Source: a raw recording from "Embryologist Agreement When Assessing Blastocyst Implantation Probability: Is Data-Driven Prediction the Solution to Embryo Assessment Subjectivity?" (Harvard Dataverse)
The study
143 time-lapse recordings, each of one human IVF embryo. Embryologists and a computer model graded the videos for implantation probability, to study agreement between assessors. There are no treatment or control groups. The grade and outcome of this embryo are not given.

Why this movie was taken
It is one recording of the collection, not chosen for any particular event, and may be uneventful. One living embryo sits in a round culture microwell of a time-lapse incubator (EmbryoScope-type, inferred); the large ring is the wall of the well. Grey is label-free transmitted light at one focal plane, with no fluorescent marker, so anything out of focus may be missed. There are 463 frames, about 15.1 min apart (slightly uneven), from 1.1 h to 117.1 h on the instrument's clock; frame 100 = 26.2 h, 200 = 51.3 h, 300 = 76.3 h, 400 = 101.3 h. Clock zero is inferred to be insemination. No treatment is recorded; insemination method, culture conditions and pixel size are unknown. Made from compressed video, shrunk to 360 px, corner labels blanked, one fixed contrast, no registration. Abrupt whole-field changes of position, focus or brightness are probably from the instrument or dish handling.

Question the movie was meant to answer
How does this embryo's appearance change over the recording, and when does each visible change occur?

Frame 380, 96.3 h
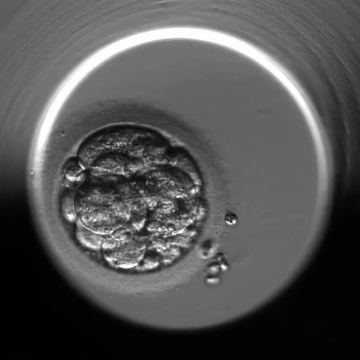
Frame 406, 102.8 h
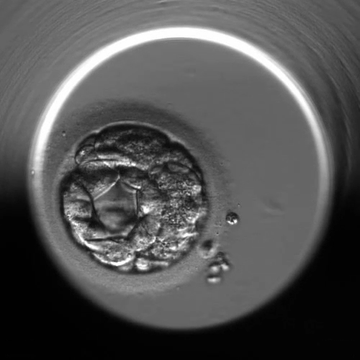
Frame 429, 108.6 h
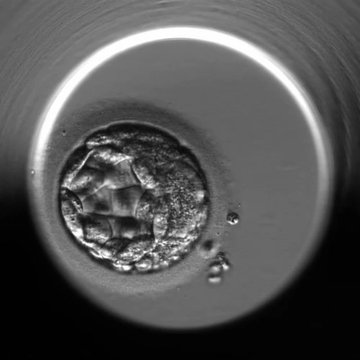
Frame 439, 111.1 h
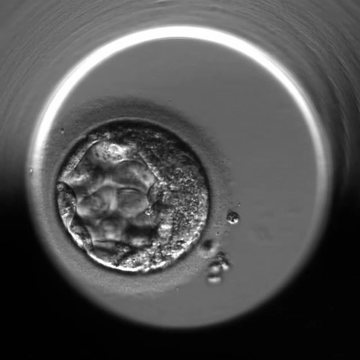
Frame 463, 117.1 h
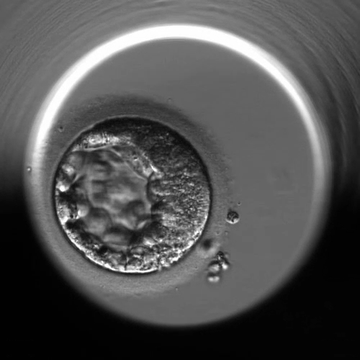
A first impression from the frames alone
A lumpy fragment field becomes a smooth, finely granular crescent without resolved cell borders. Seen: bright vesicles occupy this sector from 28 h and are still lumpy at 107-108.6 h. By 111.1-113.6 h the outline is smooth and the mass looks finely and evenly granular. Flattening between the expanding embryo and zona would smooth the contour, but the fate of the fragments is unexplained. Inference: they could be compressed, resorbed, engulfed, or covered by spreading cells. The even grain also resembles undivided early cytoplasm, so the crescent might contain large arrested blastomeres rather than inner cell mass.

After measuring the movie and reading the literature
Embryo fragments pressed flat as blastocyst expands
In one human embryo the bumpy edge of cell fragments became smooth as the embryo swelled against its shell, and part of it beaded again when the embryo shrank slightly, which suggests that debris was squeezed flat and hidden and not all cleared away.

The tests that would settle the mechanism (focal stack, nuclear stain, zona removal, a full collapse of this embryo) could not be run. What follows is one event in one embryo.

This embryo sheds many fragments at its first division. They collect at the lower right and persist to the morula stage. A cavity opens on the left at about 100 h, and the right side becomes a granular crescent. The reported smoothing of the fragment field between 108.6 and 113.6 h is confirmed.

It is two events. Inside the crescent, coarse contrast fell gradually from 86 to 109 h while fine grain stayed constant. At the rim, right-hand roughness fell from 0.91 to 0.33 px in frames 431-438, and beading of the lower-right edge fell from about 1.2 to 0.46 px by frame 440 and 0.32 px by 453, while the embryo expanded.

From frame 455 the embryo shrank by about 2.5 px in radius, and beads returned at lower right, up to 0.84 px. This suggests that some discrete material was still there. The test is imperfect. The right sector stayed smooth. Beading was higher at frame 459 than at 440 at nearly equal radius, it had risen during slight growth at 400-428, and one of two debris patches sharpened as the beads returned, so focus may contribute.

One of the three other movies gives a clearer case. In FRGD_1414 a cell left out of the compacting morula is pressed into a smooth granular rim until its border is no longer resolved. A collapse at frame 363 exposes a separate body outside the trophectoderm. Smoothness and even grain therefore do not show that excluded material has gone, nor that a crescent is inner cell mass. In the main embryo, radial bands and bulges suggest several cells, but no nuclei are resolved.

Compression against the zona is the best explanation of the contour change, at about 75%. Engulfment, fusion or covering by trophectoderm may contribute and are untested. The core texture needs another cause.

This is known biology. The nearest paper opened, a review of human embryo fragments, states that excluded fragments are hard to see as the blastocoel grows and visible again on collapse (PMC8836137). Hidden fragments are common in expanded cattle blastocysts (PMC7813684), and a human case describes fragments pushed aside in a blastocyst that led to a live birth (PMC6077517). Only the timing in this embryo is left as new. The source paper could not be opened; its record concerns embryo grading.

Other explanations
1. Resorption, fusion or engulfment of fragments: about 30% for a partial contribution, about 10% as main cause of the rim change. For: published for human fragments and trophectoderm; the right sector did not reverse. Against as main cause: partial return of lower-right beading. Fragment number could not be followed.

2. Trophectoderm spreading over the fragments: about 25% as a contribution. A thin layer lines the cavity side of the crescent at frames 443-456; no outer layer is resolved. Not separable from compression at one plane.

3. Crescent made substantially of large arrested or excluded blastomeres: about 30%. For: the excluded cell of FRGD_1414 looks alike; excluded cells are common after partial compaction (29.5% excluded only plus 12.5% both, of 281 morulae). Against a single large cell: radial bands and inner bulges at 461-463. No nuclei are resolved, and even grain does not decide.

4. Focus shift: about 10% as main cause of the smoothing, since debris sharpness hardly changed at 428-444; about 25% as a contributor to the later return, since one debris patch sharpened from 17.2 to 18.9 while the other fell from 21.0 to about 20 (frames 456-460).

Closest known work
Nearest: PMC8836137 (opened, passages), review of human embryo fragmentation. It states that fragments commonly do not take part in blastocyst formation, that this is usually not very visible as the blastocoel grows and the zona thins, and that it is more visible on collapse or contraction. Same mechanism and same reversal. Left over here: only the timed measurements in one embryo and the finding that core texture changed before the rim. It cites fragment internalization (Hardarson 2002) and trophectoderm phagocytosis (Li 2016), neither opened.

PMC7813684 (opened, passages), bovine: over 42% of expanded blastocysts had cells or fragments under the zona, hard to establish before mechanical separation, presumed hidden by pressure of the expanding blastocyst. Same hiding; other species and method.

PMC6077517 (opened, passages and text from Methods on): heavily fragmented human embryo, fragments pushed aside at blastocyst stage, collapse and re-expansion, live birth. Same course; texture and contour not analysed.

PMC9883889 (opened, passages): frequencies of excluded and extruded cells.

PMC8085119 (opened, passages), mouse: over 20% of apoptotic cells engulfed by neighbours. Supports rival 1.

PMC11092204 (opened, passages), review: fragments can disappear or be internalized during cleavage.

PMC13059644 (opened, passages): fragmentation scored within inner cell mass and trophectoderm; not this event.

PMC8356461 (abstract opening only): expelled debris used for genetic testing.

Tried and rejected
- Contour traces with a wrong centre or clipped radius discarded (and the lower-right and left contour and rim-band values of). Core texture of a check kept.
- One single late change from lumpy to granular rejected: the core texture changed before the rim.
- Complete resorption disfavoured as the main reading, not excluded: beading returned at lower right but not at right.
- Size alone as the cause of beading rejected: different beading at nearly equal radius, frames 440 and 459.
- A single large undivided cell filling the crescent disfavoured, not excluded.
- Projection and excerpting: none was applied. The main movie is one focal plane with every source frame kept. Loss of lumps from that plane could still imitate smoothing. Shrinking from 500 to 360 px and video compression may hide fine borders, but being constant they should not create a timed change; varying compression was not tested. FRGD_1414 was resampled in time, which could not create its cell.

